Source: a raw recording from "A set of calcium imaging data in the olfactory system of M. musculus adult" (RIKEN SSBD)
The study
In vivo two-photon GCaMP imaging of adult mouse olfactory sensory neurons, their axon terminals in glomeruli, and mitral/tufted cells, comparing activity during nasal airflow and during odors at several dilutions.

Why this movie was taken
It is one of many recordings, mostly narrow strips scanned at about 28 Hz to follow single sniff cycles. A tracheotomized mouse receives artificial sniffing (one cycle per 0.6 s, inferred) and butyric acid 1:100 (inferred from the label) for 12 s. GCaMP3 reports calcium in mitral/tufted cells, inferred to be dendrites in glomeruli. Stimulus times were not recorded; onset near 55 s is inferred from sampled trials of the series. Both panels show the same 433 x 24 µm strip (0.66 µm per pixel, enlarged 3x). Top: fluorescence. Bottom: dF/F against 48-53 s; black no change, red/yellow/white increases, blue/cyan decreases. There are 276 frames, 0.101 s apart, each the mean of 3 scans, covering 48.0-75.9 s of 81 s. No motion or bleaching correction; blurring limits fine detail.

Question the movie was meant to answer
Does mitral/tufted cell calcium change around the odor period, and if so where, when and in which direction, and is any change related to the sniff cycle?

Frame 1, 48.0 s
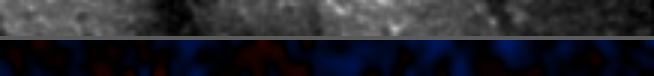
The mitral/tufted cells are near their pre-odor calcium level, though the sniff cycle is probably still driving them. These are the olfactory bulb's output neurons. Each normally sends an apical dendrite into one glomerulus, where sensory axons sharing a receptor type release glutamate onto its tuft, directly or through external tufted cells. Periglomerular and short-axon cells restrain that input, while granule cells inhibit the lateral dendrites deeper down. An odor can therefore raise calcium in one glomerulus and lower it in its neighbour.

The strip crosses several patches of GCaMP3-bearing neuropil, probably dendritic tufts of neighbouring glomeruli. A dark gap roughly 35 µm wide separates two of them and could be a blood vessel or a border of unlabelled juxtaglomerular cells. Small bright spots may be thicker dendrites.

Because tracheotomy separates breathing from nasal airflow, artificial sniffs set the rhythm of input. Airflow alone excites sensory axons in about half of glomeruli in other work (PMC13116878), so the experiment asks what butyric acid adds to, or removes from, that drive. Now the bright patch sits about 3% below reference over nine tenths of its area, while the neuropil before the gap and the dim patch beyond it show only scattered flicker. A shallow dip in one glomerulus could be a pause between sniffs, but one frame cannot reveal sniff phase. This moment belongs to the reference window, so values near zero do not mean silence.

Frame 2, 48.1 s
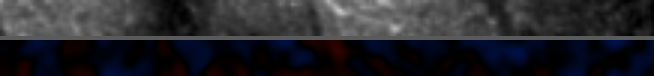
The tufts of the bright patch gain a little calcium over this tenth of a second, about one sixth of the inferred sniff cycle. Their mean climbs by about 3%, from the dip at 48.0 s back to reference, and the rise is strongest at the patch's sharp border. The other presumed glomeruli change by only about 1%, and the weak rise in the neuropil beyond the dark gap has faded.

The change inside the bright patch is two to three times its frame-to-frame noise and is shared across its width, as expected when tufts drawing on the same sensory axons, and coupled electrically and synaptically, begin to respond together. It could be the upstroke of airflow-driven input. The small patches that come and go elsewhere are better explained by photon noise: they do not fill a glomerulus, and GCaMP3 would still show most of a real dendritic transient one frame later.

Slight brain movement from heartbeat or breathing could also bring brighter dendrites into view at the border, but the dendrite-like landmarks shift by only about half a micrometre. One step cannot establish a rhythm; a fall and a second rise 0.6 s later would.

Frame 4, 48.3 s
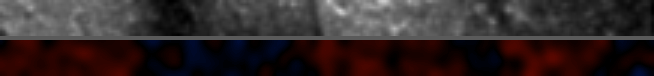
The tufts of several neighbouring glomeruli now gain calcium together, as sniff-driven input should make them do. The dF/F rises weakly, by about 4-6%, across the whole of the neuropil before the dark gap, the bright patch and the dimmer neuropil beyond it. The dim patch between the gap and the bright patch stays near or slightly below baseline, and the contrast at their sharp border suggests separate glomeruli.

The first two patches begin rising about 0.1 s before the far one. In other work glomeruli differ in sniff latency, but one frame is too little to claim that here.

No odor is expected yet, so airflow probably drives sensory axons or their tufts. The flat patch may be driven later in the cycle, receive weaker input or meet more inhibition; a single moment cannot separate these. Brain movement could mimic a shared rise, so repetition every 0.6 s is the test.

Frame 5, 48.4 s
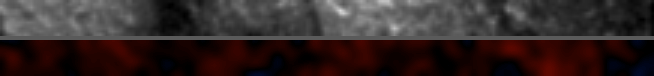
The mitral/tufted tufts still hold a weak calcium rise, but it is now spread differently between glomeruli. The dim patch between the dark gap and the bright patch, near or below baseline 0.1 s ago, now rises by about 3%. The neuropil before the gap has weakened, while the dim neuropil beyond the bright patch keeps the strongest rise, nearly 7%.

The middle patch therefore seems to respond, only later than its neighbours. Sniff-driven sensory input could reach glomeruli at different latencies, with GCaMP3 smoothing each response.

Tissue movement is the main alternative. The dark gap looks narrower from its middle-patch side, but the dendrite-like landmarks move by less than half a micrometre and the sharp border of the bright patch stays put, so brightening neuropil beside the gap is at least as likely. A small change of depth could still alter dF/F without any calcium change. The middle patch's rise is about three times the noise of its mean, so it is probably real, but only a repeat about 0.6 s later would support a sniff rhythm.

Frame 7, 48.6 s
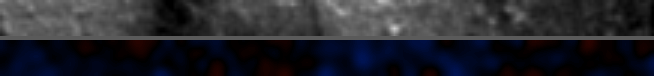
The mitral/tufted tufts have lost their shared calcium rise within about 0.2 s, and several now sit slightly below the reference level. The weak increase breaks into mixed flicker first. A faint decrease then spreads over the bright patch and much of the neuropil before the dark gap, while the middle and far patches hover around zero.

This could be the trough of a sniff-driven rhythm: input pauses, the tufts clear calcium, and the signal dips below a reference that averages peaks and troughs. A dip here would not by itself mean inhibition. Peak to trough in roughly 0.2-0.3 s fits half of the inferred 0.6 s cycle, and the bright patch last dipped 0.6 s ago, at 48.0 s.

GCaMP3 is fast enough for this: at body temperature its calcium release has a half-time near 0.13 s, judging from a comparison with a faster derivative (PMC4630588), and a ripple of a few percent needs only partial decay. One thick dendrite-like spot at the edge of the bright patch dims with its patch while a neighbour stays bright. A slight depth change could contribute, but landmarks barely shift sideways. A renewed rise near 48.9-49.0 s would favour a rhythm, though ventilation-linked movement could also be periodic.

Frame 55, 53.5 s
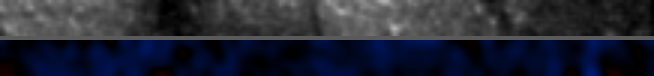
The mitral/tufted tufts have not shifted to a new calcium level since 48.6 s; they still rise and fall weakly about once per 0.6 s. In the latest cycle the bright patch climbs from a dip at 52.9 s to a broad peak near 53.2 s, then falls below reference by 53.4 s. The middle patch peaks about 0.1 s later and joins a strip-wide dip at 53.5 s.

The lag is a stable property of these presumed glomeruli: over the repeated cycles the middle patch trails the bright patch by about 0.1 s and the far patch by about 0.05 s, while the neuropil before the gap nearly keeps time with it. They probably receive airflow-driven sensory input, or inhibition, at slightly different phases. Landmarks sway at the same period by only 0.1-0.2 µm, and sway of one tissue would not readily give neighbouring patches fixed, different delays, so movement is a poor explanation for most of the ripple.

The bright patch has the largest ripple, about 4-5% either side of its mean. The present dip therefore looks like a trough between sniffs. It is not evidence of odor inhibition, since odor is not expected until about 55 s.

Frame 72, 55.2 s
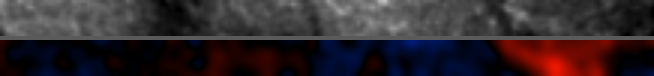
The mitral/tufted tufts of one presumed glomerulus, in the dim neuropil beyond the bright patch, now take up calcium sharply, probably as butyric acid recruits their sensory axons. Their mean jumps by about 16% within 0.1 s, far exceeding the earlier ripple, and the response covers roughly 80 µm, a plausible glomerular width. It stops at an oblique edge beside the bright patch and spares most of the outermost neuropil. Dendrite-like landmarks hardly move while the raw GCaMP3 signal brightens, so a focus shift is unlikely. Dim resting fluorescence does not explain the size either: the detector offset left in the baseline makes dF/F in a dim patch too small, if anything.

Elsewhere the ripple continues: the bright patch peaks near 54.9-55.0 s and is now below reference, while the middle patch lags and remains slightly raised. The bright patch's dip therefore resembles its usual trough and needs no lateral inhibition to explain it. The far tufts normally peak just after the bright patch, so they would now be falling too; instead they rise in its trough, which suggests that odor drives them earlier in the cycle than airflow did. Onset matches the inferred odor time, but persistence or sniff-locked repetition must be tested.

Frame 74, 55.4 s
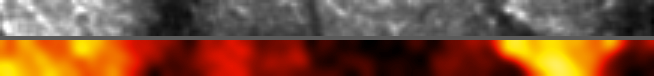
The mitral/tufted tufts of a second presumed glomerulus, the neuropil before the dark gap, now join the response. They were flat at 55.2 s, rise at 55.3 s and reach nearly 60% by 55.4 s, still below the far glomerulus, which keeps climbing past 70%. Butyric acid probably recruits sensory axons of at least two receptor types, with the 0.1 s lag perhaps reflecting receptor sensitivity or odor arrival. Calcium rises both in dendrite-like processes and in the neuropil between them, leaving a dark spot about 9 µm wide that may be an unlabelled juxtaglomerular cell.

The middle patch rises moderately, by about 20%. Its response is weakest in the gap itself and rises again to a maximum some 20 µm beyond it, within the half of the patch nearer the gap. A dip followed by a second maximum suggests tufts with their own weaker input rather than light scattered from the first glomerulus, which should fade steadily with distance, though some scatter may be mixed in.

The bright patch climbs out of its trough to about 6% above reference, as its ripple predicts. Excitation is therefore selective, with no clear odor inhibition yet; less than one sniff has passed, so persistence remains untested.

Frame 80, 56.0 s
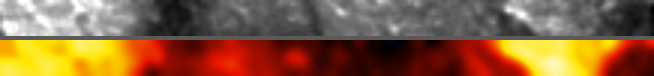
The tufts of both responding glomeruli now follow the sniff, but one swings widely while the other rides a shallow rhythm on a high plateau. In the neuropil before the dark gap, calcium peaks near 55.5 s at about 70%, falls to a still-raised 27% at 55.8 s, then climbs by 56.0 s to 82%, above the first peak. That spacing fits repeated odor pulses, each building on calcium that remains from the last. The dendrites and the dark spot dim and brighten in place, which argues against a focus shift.

The far glomerulus eases only from about 87% to 75% between sniffs and then climbs to 96%. The dip and renewed rise mean that GCaMP3 is not locked in saturation. Its receptors may be more sensitive, so that its axons keep releasing glutamate between sniffs, or tuft depolarization may outlast the input; partial indicator saturation could still flatten the swing.

The middle patch trails the first slightly, halves at 55.8 s and has nearly recovered by 56.0 s. The bright patch dips weakly around 55.8 s, 0.6 s after its last trough, and now reaches about 8%, slightly above its usual airflow peaks. Odor inhibition is therefore not evident there.

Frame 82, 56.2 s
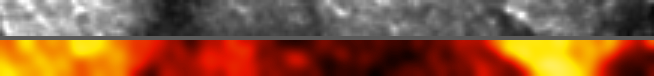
The first glomerulus has passed its second sniff-linked calcium peak and is falling again. Its tufts stay high from 56.0 to 56.1 s, then weaken across most of the neuropil by 56.2 s. The first peak was near 55.5 s, so the spacing again approximates one 0.6 s cycle. Input probably pauses between odor pulses and the dendrites clear calcium, but the level stays well above reference, so each pulse builds on what remains.

The middle patch strengthens at 56.1 s and largely holds while its neighbour falls, repeating its lag with a weaker response. The bright patch rises to about 12% at 56.1 s, roughly twice its pre-odor peaks, and partly sinks back. The rise spans its whole width, including the part farthest from the far glomerulus, so scattered light alone is an unlikely cause. The odor seems to strengthen this sniff-locked response rather than suppress it.

The far glomerulus peaked at 56.0 s and has eased from about 96% to 80%, later to peak than at its onset but again slightly ahead of the first glomerulus. Its plateau thus carries a shallow sniff rhythm, already seen as a dip at 55.8 s, and the indicator is not locked in saturation.

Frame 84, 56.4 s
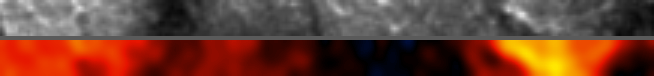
The tufts of all the responding glomeruli are now losing calcium together, probably in the pause between odor pulses. The first glomerulus keeps falling through 56.3 and 56.4 s but stays at about 35%, a higher trough than at 55.8 s. Its dendrites and dark spot dim in place, which favours calcium clearance over a focus shift. The middle patch held at 56.2 s and only now weakens, losing signal unevenly at 56.3 s and across most of its width by 56.4 s, so its lag has recurred.

The far glomerulus has dropped by about a third from its 56.0 s peak, to near 61%, over most of its area, while its core stays highest. This trough is deeper than the one at 55.8 s. A shallow sniff rhythm therefore rides on a stronger or longer-lasting input, and the deeper trough may be the start of adaptation, which the height of the next peaks will show.

The bright patch falls back to about reference, 0.6 s after its trough at 55.8 s, without going clearly below it. Its enlarged pulse was sniff-locked, and lateral inhibition still isn't required.

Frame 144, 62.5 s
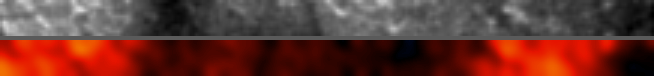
The far glomerulus has lost about half of its peak calcium during the odor, while the first keeps responding strongly to each sniff. The far peaks decline from about 96% at 56.0 s to 45% at 62.0 s, most of it with a time constant near 2 s, and the troughs sink further, so its plateau has turned into clear sniff-locked pulses. The first glomerulus adapts much less: its peaks ease from about 85% to 64%. Sensory axons have probably adapted to strong input. In other work prolonged odor reduces glomerular responses mainly at the periphery (PMC4585128), although with repeated pulses the bulb can also adapt under stable input (PMC8474650).

The bright patch does the opposite. Its sniff peaks grow from about 7-8% to 15% and its troughs no longer fall below reference, reaching about 4% at 62.4 s. Its tufts are slowly recruited, perhaps by a weak odor input that builds or by easing inhibition from adapting neighbours. A gain here also makes bleaching a poor explanation for the losses elsewhere.

Timing has shifted as well. Before odor the far glomerulus trailed the bright patch by about 0.05 s; now it leads by about 0.1 s and peaks 0.1 s before the first. The middle patch still lags, peaking near 62.2 s, and has weakened only slightly.

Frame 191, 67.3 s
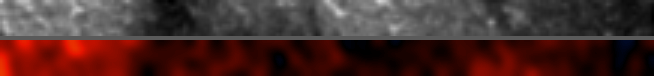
The two responding glomeruli still fired once per sniff until 67.0 s, more than 11 s into the odor, and the pulse that should follow may now be failing. Both rise sharply at 66.8 s. The far tufts peak at 66.8-66.9 s, while the first glomerulus climbs to a stronger peak at 66.9-67.0 s, keeping its roughly 0.1 s lag. Their peaks have fallen only slightly since 62.5 s, so adaptation has nearly levelled off, with troughs still sinking slowly.

By 67.3 s the far glomerulus is the first to depart from its rhythm. One cycle after its last upturn, at 66.7 s, it should be rising again; instead it keeps falling, to about 7%, below any trough of this period. The first glomerulus is at 20%, close to its usual trough, with its next pulse not due until about 67.4 s. This is near the inferred odor end, and a missing pulse there would confirm that odor drive has stopped.

The middle patch again lags, peaking near 67.1 s, weaker than earlier in the odor. The bright patch has kept its enlarged sniff response, with peaks of about 14-18%, including one near 67.0 s, three to four times those before odor. It drops between sniffs to a few percent above reference, so sustained inhibition remains unsupported.

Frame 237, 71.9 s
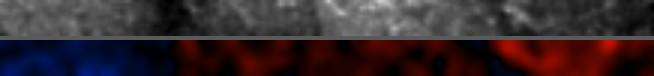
Odor drive has stopped, and the two strongest responders then part. No pulse follows at 67.4 s: the first glomerulus decays with a time constant near 0.3 s and drops below its pre-odor calcium level from about 67.8 s, while the bright patch keeps its sniff rhythm, so airflow continues. The first stays about 5-6% below reference to 71.9 s with almost no rhythm. Its sensory axons may be too adapted to answer airflow, or periglomerular inhibition or a dendritic after-hyperpolarization may be lowering resting calcium. Strip-wide bleaching is unlikely because the bright and middle patches mostly sit at or above reference.

The far glomerulus also falls silent, lying at or slightly below reference with little rhythm from 67.8 to about 69.1 s. Sniff-locked pulses then return and grow: about 6% at 69.3 s, 17% at 69.9 s and 25% at 71.7 s, well beyond its pre-odor ripple. Pulses that vanish and then build do not fit odor simply washing out. Recovery of adapted axons, with a heightened answer to airflow, is more likely, although late odor from the delivery line can't be excluded.

At the gap-side edge of the first glomerulus, one spot under 10 µm wide keeps raised calcium until about 69 s while its neighbours are already below reference. It may be a single process or cell body that clears slowly or fires at odor offset. The bright and middle patches keep their sniff rhythm, peaking at 71.7-71.8 s.

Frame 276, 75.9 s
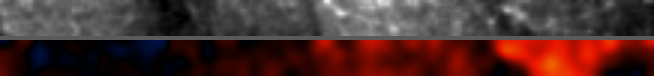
The tufts have moved partway back toward airflow-driven activity, but the far glomerulus now answers each sniff strongly. Its pulses grow to about 32% by 73.0 s and then level off near 27-32%, about three times the swing of its pre-odor ripple. Its calcium peaks at 75.3 s, drains to about 8% by 75.7 s, then climbs steeply to a matching peak by 75.9 s, one 0.6 s cycle later. Steady pulses that follow a silent period fit recovered axons or more excitable tufts better than clearing butyric acid, though lingering odor can't be excluded. The far tufts now peak with or just before the bright patch, whereas before odor they trailed it, so timing has not returned to its starting state either.

The first glomerulus lies mostly below reference but less deeply than before, and reaches it briefly at 75.2 s and again at 75.9 s. A weak sniff ripple has also returned there. Its suppression is therefore lifting slowly, as recovery from adaptation or inhibition might.

The bright patch bottoms near 75.6-75.7 s and rises across most of its width by 75.9 s, while the middle patch only begins to follow, keeping its lag. Such staggered timing on nearly fixed landmarks is hard to explain by movement alone.

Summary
Mitral/tufted cell tufts gather sensory axon input within glomeruli, where local inhibition shapes what passes onward. From 48.0 to 55.1 s, several presumed glomeruli carried only a weak calcium ripple of about 0.6 s, probably driven by airflow, each with its own delay. At 55.2 s the far glomerulus rose sharply, and the first followed within 0.1 s, probably as butyric acid recruited their sensory axons. The far one rode a high plateau with a shallow rhythm, then adapted within a few seconds to clear sniff-locked pulses of about half the height. The first pulsed strongly throughout, easing from about 85% to 62%. The middle patch responded weakly and later. The bright patch was slowly recruited: its sniff peaks grew from about 5% before odor to 14-18% late in it. The last odor pulse came at 66.8-67.0 s and none followed, placing the end of odor drive near 67.0-67.4 s, about 12 s after onset. Afterwards the first glomerulus stayed mostly just below reference until about 75 s. The far one fell silent for about 1.5 s, then regained sniff responses that grew to a steady 27-32% by 73 s.

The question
The movie answers it partly, but clearly for excitation. Calcium rises strongly in two presumed glomeruli from 55.2-55.4 s, weakly in the middle patch, and gradually in the bright patch. The rises follow the sniff period throughout, while airflow rhythm continues before and after. Odor also changes timing: the far glomerulus trails the bright patch by about 0.05 s before odor and leads it by about 0.1 s during odor. No sustained decrease appears during odor; a weak one follows in the first glomerulus (about 5%, from 67.8 s) and briefly in the far one. Three further trials of the same strip and odor show the same pattern. Sniff phase and true odor timing remain unknown because neither was recorded. Without a clean-air control the movie cannot prove odor specificity, and tuft signals do not report spikes directly.

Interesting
1. The first glomerulus falls about 5% below reference for about 7 s after odor and nearly loses its sniff rhythm. This could be sensory adaptation, lingering inhibition or after-hyperpolarization. Fairly sure, because it repeats between trials. Image axon terminals and tufts together, with and without GABA-B block.

2. The far glomerulus is silent from about 67.8 to 69.1 s, then answers sniffs with about three times its pre-odor swing. Growing pulses argue against simple washout; recovery from adaptation with raised excitability, or late odor from the delivery line, could explain them. Sure of the sequence, unsure of its cause. Measure odor with a photoionization detector and pause airflow after odor.

3. The bright patch gains sniff response while the far glomerulus loses it. Weak odor input that builds, or release from inhibition by adapting neighbours, could explain this. Fairly sure of the gain, unsure of its cause; slow focus drift could add to the raised baseline. Block inhibition locally and vary odor duration.

4. Within the first glomerulus, peaks at one side of the sampled edge fall by about a quarter (kymograph, 55.3-67.0 s) while the other side changes little; troughs deepen on both. Tufts of different cells may adapt differently. Moderate confidence, since half-micrometre drift could contribute. Repeat with sparse labelling and motion correction.

